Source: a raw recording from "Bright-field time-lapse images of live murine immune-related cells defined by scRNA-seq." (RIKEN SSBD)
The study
The depositors filmed single live mouse cells, then isolated each with an automated cell picker and profiled it by single-cell RNA sequencing, which gave its type. One set covers three cell lines (T cell, leukemia, hematopoietic progenitor), the other primary blood CD4+ T, CD8+ T and B cells.

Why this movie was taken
It is one of many recordings in a collection pairing label-free images with a sequencing-defined cell type; it was not chosen for any event and may be uneventful. It shows one cell of the leukemia line, from the three-line set, apparently imaged as a mixture (inferred from the file name). No treatment or control is recorded; medium, temperature and substrate are unknown. Greyscale bright field, Nikon Ti2-E, 20x objective, one focal plane; brightness is optical contrast and depends on focus, not a reporter. 30 frames, 1 min apart, 0 to 29 min. The field is 32 x 32 µm, enlarged 4x to 0.08 µm per pixel, with fixed contrast and no frame averaging. The crop appears re-centred on the cell, so travel cannot be read and surroundings may shift. Other cells in view are of unknown type.

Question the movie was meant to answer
No specific question is stated; what do the outline, surface and internal texture of this cell look like over 29 min, and do they change?

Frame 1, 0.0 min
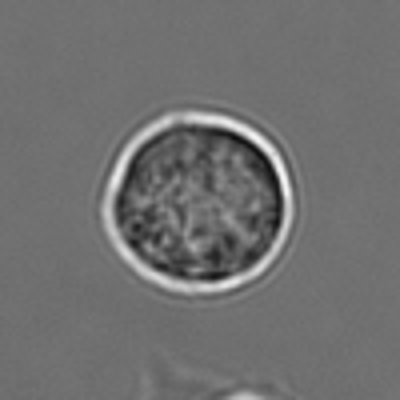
This leukemia cell is a single, rounded, non-spread cell, as expected of a blood-derived line that grows in suspension or only loosely attached. A tensioned actomyosin cortex beneath the plasma membrane sets its shape, pulling the cell toward a sphere against internal pressure; where cortical tension or membrane attachment varies locally, such cells can flatten, bleb or extend protrusions. In leukemic blasts the nucleus typically fills most of the cell, leaving a thin cytoplasm packed with mitochondria, vesicles and granules. The recording asks how steady this surface and interior are over half an hour, in a cell whose identity comes from its transcriptome.

At the start the cell looks intact and viable: its refractile edge is continuous, about 14–15 µm across, with no blebs or protrusions. It is not perfectly round, since a blunt corner on one flank and flatter stretches beside it suggest slightly uneven cortical tension or weak contact with the substrate. Coarse granularity fills the interior and is strongest toward the lower left margin, where organelles are probably concentrated, while the smoother upper right may overlie the nucleus. No nuclear boundary can be resolved in this unlabelled single plane, so cell-cycle stage is open. A neighbour of unknown type, with a thin, sheet-like edge, lies nearby without touching it.

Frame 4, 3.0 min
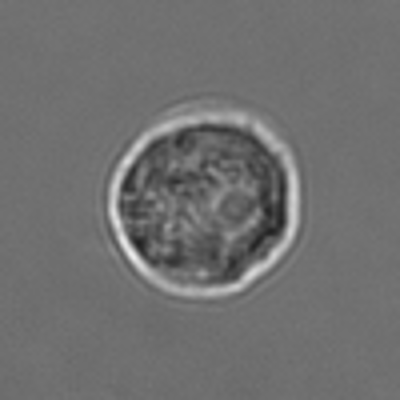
The leukemia cell is actively remodelling its cortex, so its roundness is a shifting balance rather than a fixed state. Within one minute its flanks flatten and meet at blunt corners; a minute later it is nearly round again, and by 3 min the margin is dented on the lower right and notched on the upper right, with a faint thin fringe over the top. Actomyosin probably contracts and relaxes in local patches, while the fringe may be a low bleb or a small actin-driven ruffle. Weak, changing substrate contact or rolling could also contribute. Overall width stays near 15 µm, which argues against gross swelling or shrinkage.

Inside, a smoother region becomes clearer on the right, while coarse granules stay mostly on the opposite side. This supports an off-centre nucleus with organelles displaced around it. The ring there at 3 min, 3–4 µm across, is smaller than a whole nucleus and might be a nucleolus or vacuole; a change in focal level could also have revealed it.

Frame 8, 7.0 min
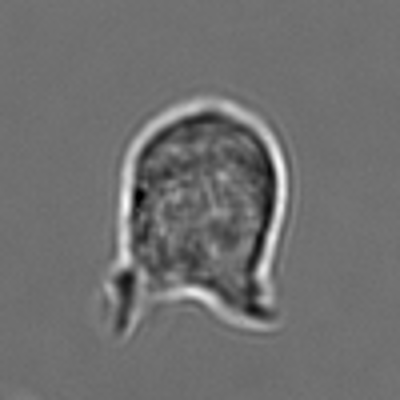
The leukemia cell abruptly breaks its symmetry, going from a rounded body to a polarised one with two protrusions. The dents of 3 min are gone by 4 min, and the cell stays nearly round until a faint nub, probably an early protrusion, pokes through the lower left margin at 6 min. Within the next minute a narrow extension about 5–6 µm long stands near that site and a shorter, flatter one flares from the opposite lower corner, while the body narrows to about 13 µm.

The margin between them bows inward, as membrane does under tension between two anchored points. Local actin polymerisation with new adhesions probably drives this; blebs would be rounder. Whether this side is the front, or a rear held by tethers, is open because travel is hidden.

The 3 min ring does not persist clearly, so it was probably a passing focal or rotational view, weakening the nucleolus or vacuole reading.

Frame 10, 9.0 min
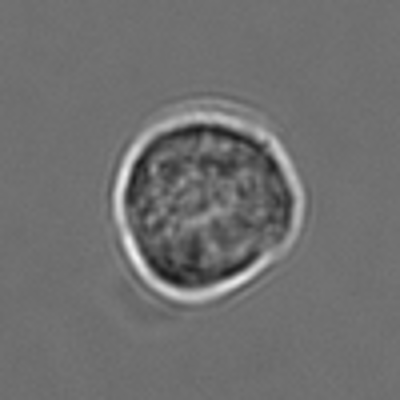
The leukemia cell abandons its polarised shape almost as fast as it formed, taking both protrusions back within a minute and rounding up by 9 min. At 8 min only blunt corners remain, with a shallow notch where the margin bowed inward. A dark spot on the flank keeps its place from 7 to 8 min, so real retraction is more likely than the cell rolling the protrusions out of view. Cortical actomyosin probably pulled the membrane back as actin assembly faded and any adhesions let go; the adhesions I suggested at 7 min must have been weak or short-lived.

A large, strongly defocused round body, roughly 17 µm across, overlaps the left flank at 8 min and is gone at 9. It is probably a floating cell or droplet in another plane, and it shows that loose objects can cross this view within a minute.

The rounded cell is about 15 µm across, close to its starting size, so the narrowing was probably redistribution, not volume loss. The right flank now carries a low, paler bulge between two small notches, and a faint crescent caps the top as it did at 3 min; each could be a broad bleb where the cortex is locally weak, or a thin ruffle. The lower right interior stays relatively smooth, compatible with an off-centre nucleus, though no nuclear boundary is clear.

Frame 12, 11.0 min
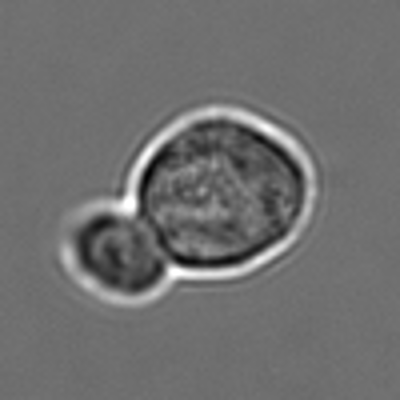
The leukemia cell appears to push a large lobe out of its lower left flank, the side that protruded at 7 min, while the low bulge on its right flank is lost by 10 min. At 9 min only a faint, out-of-focus shadow lies off that flank. An irregular outgrowth overlaps it at 10 min, and by 11 min this is a rounded body about 8 µm across, joined at a sharply pinched neck. The main body looks slightly smaller, compatible with cytoplasm being squeezed out through a weak spot in the cortex, probably as a giant bleb. The lobe's dark rim could mean a cortex is reassembling under its membrane.

A dark boundary crosses the neck, so the lobe could instead be a separate small cell that arrived from above or below focus; cytoplasmic continuity is not shown. Its unequal size and sudden appearance without a progressive furrow argue against division. Granules inside the main cell also rearrange, with no clear nuclear outline.

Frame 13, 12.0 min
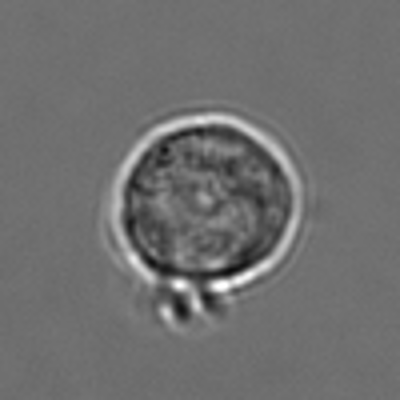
The leukemia cell rounds up as the large lobe disappears within a minute, and the body regains size as it goes. Its mean rim diameter rises from about 13.5 to 14.0 µm, a gain of roughly 4%, close to the 5–6% expected if an 8 µm lobe emptied back into it; the 9 min value was 14.2 µm. This favours a giant bleb or pseudopod of the cell itself, with cortical actomyosin driving its contents back. Blebs in other cells typically retract over 1–2 min (PMC4632591), so clearing a lobe this large within a minute would be quick. A separate small cell or fragment that left focus remains possible, since a focal shift could also change the apparent size.

The rim has closed where the neck stood, with only a thin pale fringe along that flank, perhaps membrane not yet smoothed out. Two stubby projections, about 3 µm long, now stand side by side on the lower margin, roughly an eighth of a turn from the old neck. They could be new blebs or ruffles, folded membrane left by the lobe and carried round by rotation, or attached debris. Coarse granules are redistributed, compatible with cell rotation or internal flow, while the intact edge argues against lysis.

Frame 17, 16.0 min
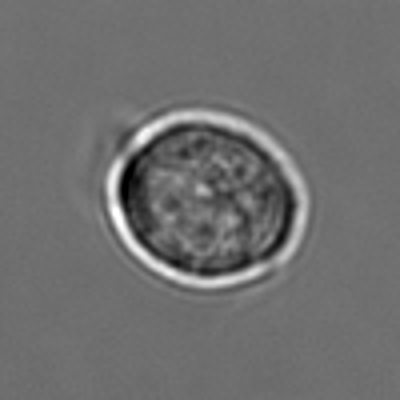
The leukemia cell withdraws its surface activity into a smooth, rounded cortex, then elongates slightly again. Both stubby projections are gone by 13 min, which fits short-lived blebs or ruffles better than firmly attached debris, although rotation or detachment could also hide them. At that moment a pale crescent lies on the lower right flank between the outer margin and a dark inner line. This is probably a shallow bleb, with membrane lifted off a cortex that stays behind as the line; a fold seen edge-on is the alternative. It is gone by 14 min, as expected if cortical actomyosin reassembled and pulled the membrane in.

The body is egg-shaped at 14 min, rounder at 15, and a tilted oval of roughly 16 by 14 µm at 16, so tension is probably redistributing without obvious volume change. A notch and faint, thin veil now mark the upper left flank, perhaps an out-of-focus ruffle or a passing neighbour. Granules keep rearranging, and no nuclear boundary is clear.

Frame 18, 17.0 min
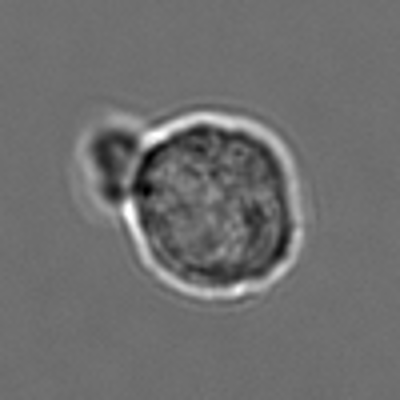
The leukemia cell appears to push out a second large protrusion, this time from the upper left flank, where the notch and thin veil stood at 16 min. A blurred lobe with dark, uneven contents, about 4–5 by 6–7 µm, now joins the body there. The bright margin fades along the junction, as expected if cytoplasm continues into the lobe, though a separate cell pressed against it could look similar. Its irregular outline and the veil before it suit an actin-rich pseudopod, partly out of focus, better than a simple round bleb.

The lobe at 10–11 min also followed a faint shadow, so this recurrence further supports protrusions made by the cell itself over a visiting cell, without proving it.

Meanwhile the body loses its tilted oval shape, becoming about 14 by 15 µm with blunt corners and a small kink along the lower margin. Cortical contraction is probably uneven and may be driving some cytoplasm into the lobe, though the body shows no measurable shrinkage and a lobe this small would hardly cause any.

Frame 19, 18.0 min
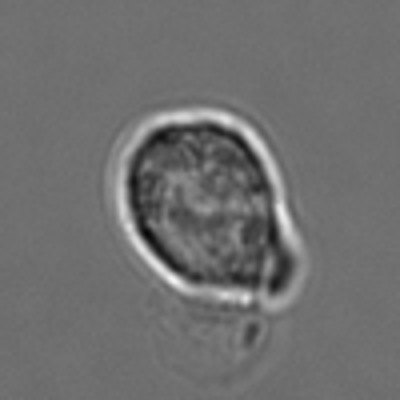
The leukemia cell appears to switch its protrusive side within a minute: the upper left lobe is gone, its flank smoothly closed, and activity now lies almost opposite. From the lower right flank the cell extends a blunt knob about 3 µm wide, and its outer margin runs unbroken into the body, which supports an outgrowth of this cell rather than a neighbour. A pale line still partly divides knob from body, perhaps a membrane fold or remaining cortex.

Beside it, a faint rounded veil about 9 µm across holds one dark granule. Its low contrast suggests a thin, organelle-poor lamella or ruffle, or a bleb out of focus; an out-of-focus cell or fragment remains possible. The body draws into an egg about 13 µm wide tapering toward this side, as expected if cortical contraction pushes cytoplasm that way. Retraction plus new outgrowth seems likeliest, but granules have rearranged, so the cell could have rolled the old lobe round.

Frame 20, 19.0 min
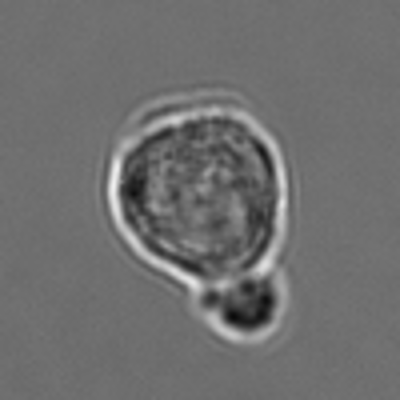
The leukemia cell consolidates its protrusive activity into one stalked, organelle-laden-looking lobe. The narrow knob of 18 min is replaced by a dense lobe about 5 µm across with a 2 µm bud at its base, roughly a twelfth of a turn around the lower margin, so the knob probably swelled as the cell rotated or the protrusion shifted along the cortex. The dark line inside the body's edge breaks at the neck, suggesting continuous cytoplasm and favouring an outgrowth over an attached neighbour. The faint veil is gone, perhaps withdrawn or drawn into the lobe.

On the opposite flank, a thin crescent about 1.4 µm deep now caps the body, probably a low ruffle or shallow bleb. A sheet at one end and a knob at the other resemble the front and uropod of migrating leukocytes, but with travel hidden this is only a guess. Inside, pale curved lines parallel the lower margins; they may trace a large nucleus's edge, or be cortical folds or focus fringes.

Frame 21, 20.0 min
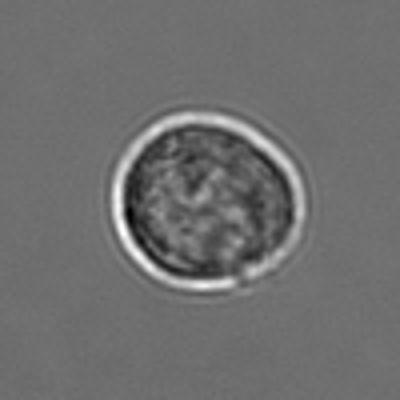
The leukemia cell rounds up again, losing the dense lobe with its bud and the opposite crescent within one minute. Its margin is almost closed, but a small notch interrupts it close to where the neck stood, with a dark patch just beneath and a fainter, uneven edge beside it. This is probably where membrane and cytoplasm have just been drawn back and the cortex is still smoothing out. The pale curved line along the lower left margin keeps roughly its place, a weak argument against in-plane rotation because the finer granule pattern has largely rearranged, and the lobe could also have rolled beneath the cell.

The body is now about 15 by 14 µm, and its mean diameter has risen by only 1–2%. That is about what a returned 5 µm lobe would add, so full retraction is compatible with the size, though a change this small also lies within the scatter between lobe-free moments. Shedding of the lobe as a fragment would also leave a notch and remains possible. Losing both ends together shows that the front–uropod resemblance did not last.

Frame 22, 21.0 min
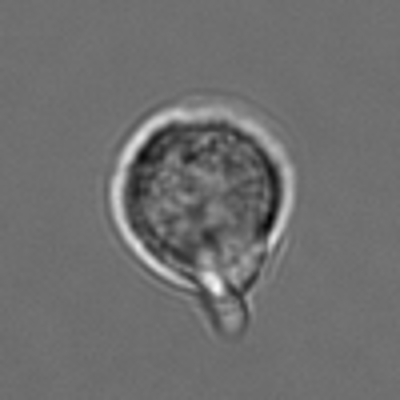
The leukemia cell re-extends a protrusion from almost the same cortical site, where the notch and dark patch lay at 20 min. A finger about 3 µm wide and 4–5 µm long now projects there, and the body tapers toward it as a pear, narrowing from about 15.5 to 14.5 µm. Beside the finger, a paler, finely granular wedge loses the bright rim seen elsewhere, as expected of a thinner region where cortex or membrane is spreading outward. The site is probably a persistent weak or actin-active patch, with contraction elsewhere pushing cytoplasm toward it. This repeat makes wholesale shedding at 20 min less likely, though a lobe hidden beneath the cell could have swung back into view.

The finger's base is very bright and continues slightly into the body; this could be a tightly curved neck focusing light, a membrane fold or a vacuole. Opposite, the margin flattens under a faint fringe, perhaps a low ruffle, so two-ended activity may be returning, but direction of travel remains unknown.

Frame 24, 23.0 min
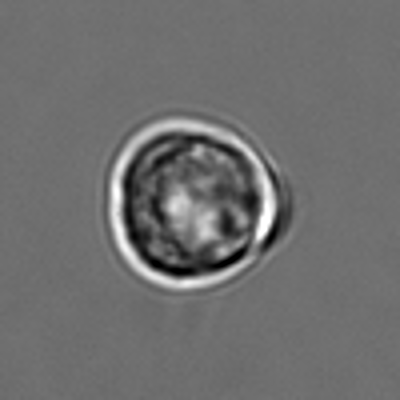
The leukemia cell pulls its finger back in and rounds up, then raises a much lower, broader cap on a different part of its surface. By 22 min the finger is a bright, creased nub about 3 µm wide at the same site, and the pale wedge beside it has closed. This intermediate favours real retraction by cortical actomyosin over shedding; the brightness is probably membrane folded as it is drawn in.

By 23 min that site is smooth, while a dark-edged crescent about 1.5 µm deep spans the right flank, roughly a quarter turn away. It is probably a shallow bleb or thin ruffle lying over a persistent bright body edge. The cortex may have switched its active site, or the cell may have rolled the old one round. Very faint parallel streaks also run about 4 µm outward from the lower margin, possibly a thin tether or membrane thread out of focus.

Inside, fine granularity gives way to large pale patches and dark spots. Such a wholesale change within a minute probably reflects a shift in focal level or rotation, as may the smaller body, about 14 µm, so neither shows new vacuoles or shrinkage.

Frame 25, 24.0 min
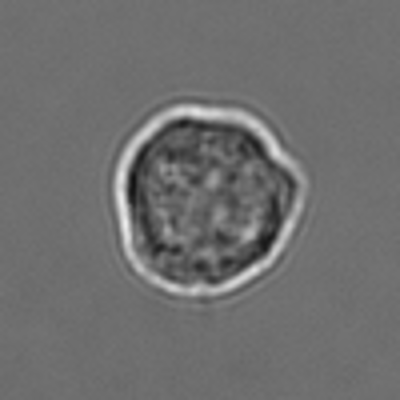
The leukemia cell keeps the cap it raised at 23 min and turns it into a blunt, pointed bulge about 2 µm deep on nearly the same flank. The cell's bright rim now runs unbroken around the bulge, so this is membrane of the cell itself, not a neighbour or a loose veil. A dark line persists beneath it, roughly where the body edge would have continued. That favours a bleb, with membrane lifted off a cortex left behind, as at 13 min, although the angular tip would also suit actin pushing outward. The notch at its upper end probably marks where membrane is still held to the cortex.

Elsewhere the margin flattens into facets and a tiny notch appears on the lower edge, as expected of patchy cortical tension. Fine granularity returns and the body is again about 15 µm across, which supports a focal shift or rotation at 23 min rather than vacuoles or shrinkage.

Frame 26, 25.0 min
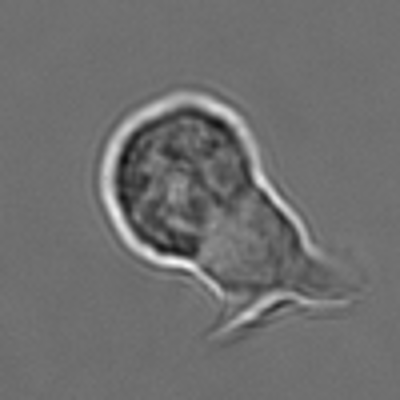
The leukemia cell breaks symmetry more strongly than at any point so far, becoming a rounded, granule-rich body with a broad extension that fans out at its tip. The bright margin runs from the body along both sides of the extension, so this is very probably the cell's own outgrowth. It reaches at least 7 µm within a minute, while the body narrows from about 15 to 12–13 µm, as expected if contraction drives cytoplasm into it.

Organelles stop abruptly at the extension's pale, finely textured base. Such exclusion, with the flared, thin tip, suggests a dense actin network in a lamella-like pseudopod; the nucleus pushed into the base could also look smooth. The end splits into two points with an inward-arched edge between them, as at 7 min, suggesting tension between adhesions. With travel hidden, it could be a leading edge or a tethered rear.

The 24 min bulge, on a neighbouring part of this flank, may have been an early actin-driven protrusion, weakening my bleb reading.

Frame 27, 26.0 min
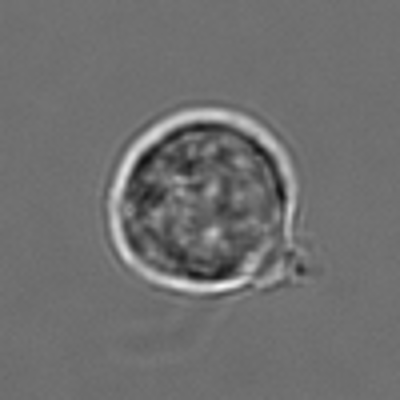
The leukemia cell collapses its forked extension within a minute and rounds up to about 15 µm across, leaving only a crumpled stub on the flank where it stood. The stub, about 4–5 µm wide at its base and 2–3 µm high, carries a dark speck and faint frayed edges. It is probably folded membrane, perhaps with a last tether. Its matching position favours genuine withdrawal over rolling out of view. Actomyosin contraction probably overcame fading actin assembly and weak adhesions, but with travel hidden, the body could equally have been pulled toward an anchored tip.

A pale band crosses the stub's base, perhaps cortex re-forming there or a membrane fold. Returned contents probably help widen the body from 12–13 µm, though rounding or focus must contribute. Granules now fill the interior fairly evenly, so the smooth zone was temporary, as expected of a dismantled actin network; a nucleus slipping back is also possible. A faint, curved band, roughly 10 µm long and only about 2 µm wide, reaches from the lower margin outward. So narrow a shape suits an out-of-focus membrane tether or retraction thread better than a neighbouring cell, and it leaves the margin near where streaks appeared at 23 min.

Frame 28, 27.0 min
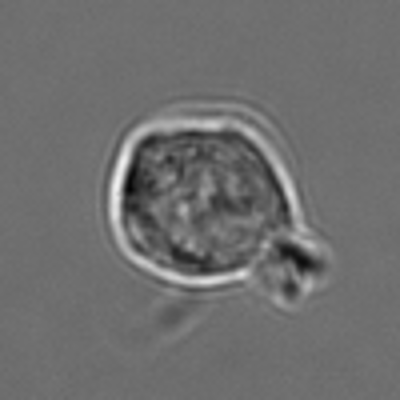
The leukemia cell re-inflates the stub left at 26 min into a knobbly lobe about 6 µm across, so that site was not simply finishing its retraction but stayed active or structurally weak. The body's bright rim stops on both sides of the junction, as expected if cytoplasm continues into the lobe, although a pale, beaded line across the neck could be remaining cortex or folded membrane. The lobe's two dark patches may be organelles pushed in or deep surface folds; its irregular outline suits an actin-rich or crumpled protrusion better than a smooth bleb.

About a third of a turn away, along the top, the margin flattens beneath a thin crescent about 1.4 µm deep, probably a low ruffle or shallow bleb. A lobe and a crescent also stood together at 19 min and, more weakly, at 21, but there they were closer to opposite. A similar fringe capped the top at 3 min with no lobe in view, so the pairing only weakly suggests two mechanically coupled ends or a transient front and uropod. Travel remains hidden. The faint band beyond the lower left flank is shorter and now contains a darker streak, still pointing at the cell as a tether would, though no junction is resolved.

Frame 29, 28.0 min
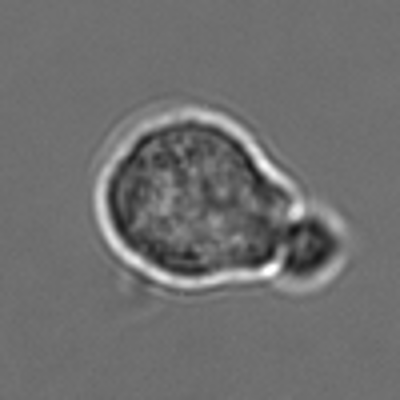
The leukemia cell keeps its lobe and reorganises it, drawing the body into a blunt cone toward it and smoothing the knobbly outgrowth into a compact, rounded head about 4–5 µm across. The flanks taper from a body about 14 µm wide to a pinched neck, where dark material bridges a gap of roughly 2 µm between bright, tightly curved corners. This supports continuous cytoplasm, although a closely attached fragment is not excluded. Cortical contraction is probably pushing cytoplasm toward this weak or active site, while stiffer cortex constricts the neck. The rounder outline now suits a pressure-filled bleb or a uropod-like knob better than the crumpled protrusion I favoured at 27 min. Its dark contents could be packed organelles, or partly a focus effect.

The thin crescent persists but now lies on the upper left flank, more directly opposite the lobe. That strengthens the idea of two coordinated ends, though not of a known front. The shadow below has faded to faint streaks, with no clear link to the cell.

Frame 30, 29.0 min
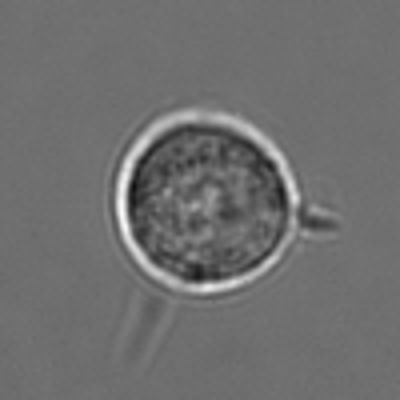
The leukemia cell takes its lobe back within a minute and springs to a nearly perfect sphere about 15 µm across, so cortical tension is again even around the body. The cone has gone, and only a thin stalk about 3 µm long and 2 µm wide remains close to the old neck, with a dimmer but almost continuous body rim across its base. It is probably collapsed, folded membrane or a tether left as cytoplasm drained back and cortex re-formed, although the lobe turned edge-on could look similar. The crescent disappears too, as at 20 min. That fits mechanical coupling of the two ends, but only weakly, since a similar fringe came and went at 3–4 min with no lobe.

The lower left shadow sharpens into a straight, out-of-focus band about 6 µm long pointing away from the cell. It has been near the cell since 26 min, with faint streaks already at 23, and another cell of this line in the same collection trails a similar thin, straight thread. A tether in another plane is therefore the likeliest reading, but no connection is resolved.

Over 29 min, this cell repeatedly extends and withdraws protrusions within minutes, returning to similar size with an intact edge, which suggests active cortical remodelling rather than progressive blebbing or lysis.

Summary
This leukemia cell keeps a rounded body, probably through tension in its actomyosin cortex, but repeatedly breaks that symmetry and restores it. Local actin assembly or cortical weakness probably lets protrusions out, and contraction draws them back; no molecule was labelled. The cell starts about 15 µm across, remodels gently to 4 min, then extends two points at 7 min and rounds up by 9. Lobes appear at 10–11 min and 17 min, each gone a minute later. The body is about 5% narrower with the first lobe and regains most of that when it goes, so that lobe was probably the cell's own; the second is less certain, and a large defocused object at 8 min shows that loose objects do pass. Two stubs stand at 12 min. From 18 min activity is more frequent and mostly on the lower right side: a stalked lobe at 19, a finger at 21, a cap at 23–24, a forked extension at 25 and another lobe at 27–28. A faint thread, probably a tether, trails from the lower margin from 26 min. By 29 min the body is round again with one thin stalk. Similar starting and final diameters and an intact edge argue against lysis or sustained swelling. Rolling or focus shifts, most clearly at 23 min, may explain some changes.

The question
The movie answers the outline and surface part clearly and the internal part only partly. The cell's default is a smooth, near-spherical outline (0 and 29 min), and it changes repeatedly, often within a minute: paired stubs at 12, a pear shape with a stalked lobe and opposite crescent at 19, a forked extension at 25. The interior stays coarsely granular and its pattern rearranges, with a distinct smooth zone only at 25 min. Rotation, focus change and true organelle movement cannot be separated, and no nuclear boundary is certain. Three other cells of this line in the collection range from mostly round with brief small protrusions to polarised with a lasting lobe and changing thin sheets, so this cell falls between them. Four cells cannot define the line, and travel stays hidden.

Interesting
1. Protrusions recur on or near the lower right flank from 18 to 28 min. This could mean a lasting weak or actin-active cortical patch. Confidence is moderate, because the cell may roll. Faster 3D imaging of membrane, F-actin and myosin, with a surface bead to track rotation, would test it.

2. A thin crescent accompanies the lobe at 19 and 27–28 min, nearly opposite at 19 and 28 but only a third of a turn away at 27, and both recede at 20 and 29, although a stalk remains at 29. The ends may be mechanically coupled, like a transient front and uropod; in T cells, losing microtubules prevents a stable uropod and lamellipodium and gives blebbing movement instead (PMC2808253). Confidence is low, because a similar fringe stood at 3 min without a lobe. Uncropped tracking with uropod markers, plus ROCK or myosin II inhibition, would test this.

3. At 25 min organelles stop at the base of a forked extension whose end arches between two points, loosely echoing 7 min. This suggests a dense actin network and brief adhesions, though the nucleus could fill the smooth zone. Confidence is moderate for exclusion, low for adhesion. Actin and nuclear dyes, Arp2/3 inhibition, and interference reflection on adhesive versus passivated surfaces would distinguish these.

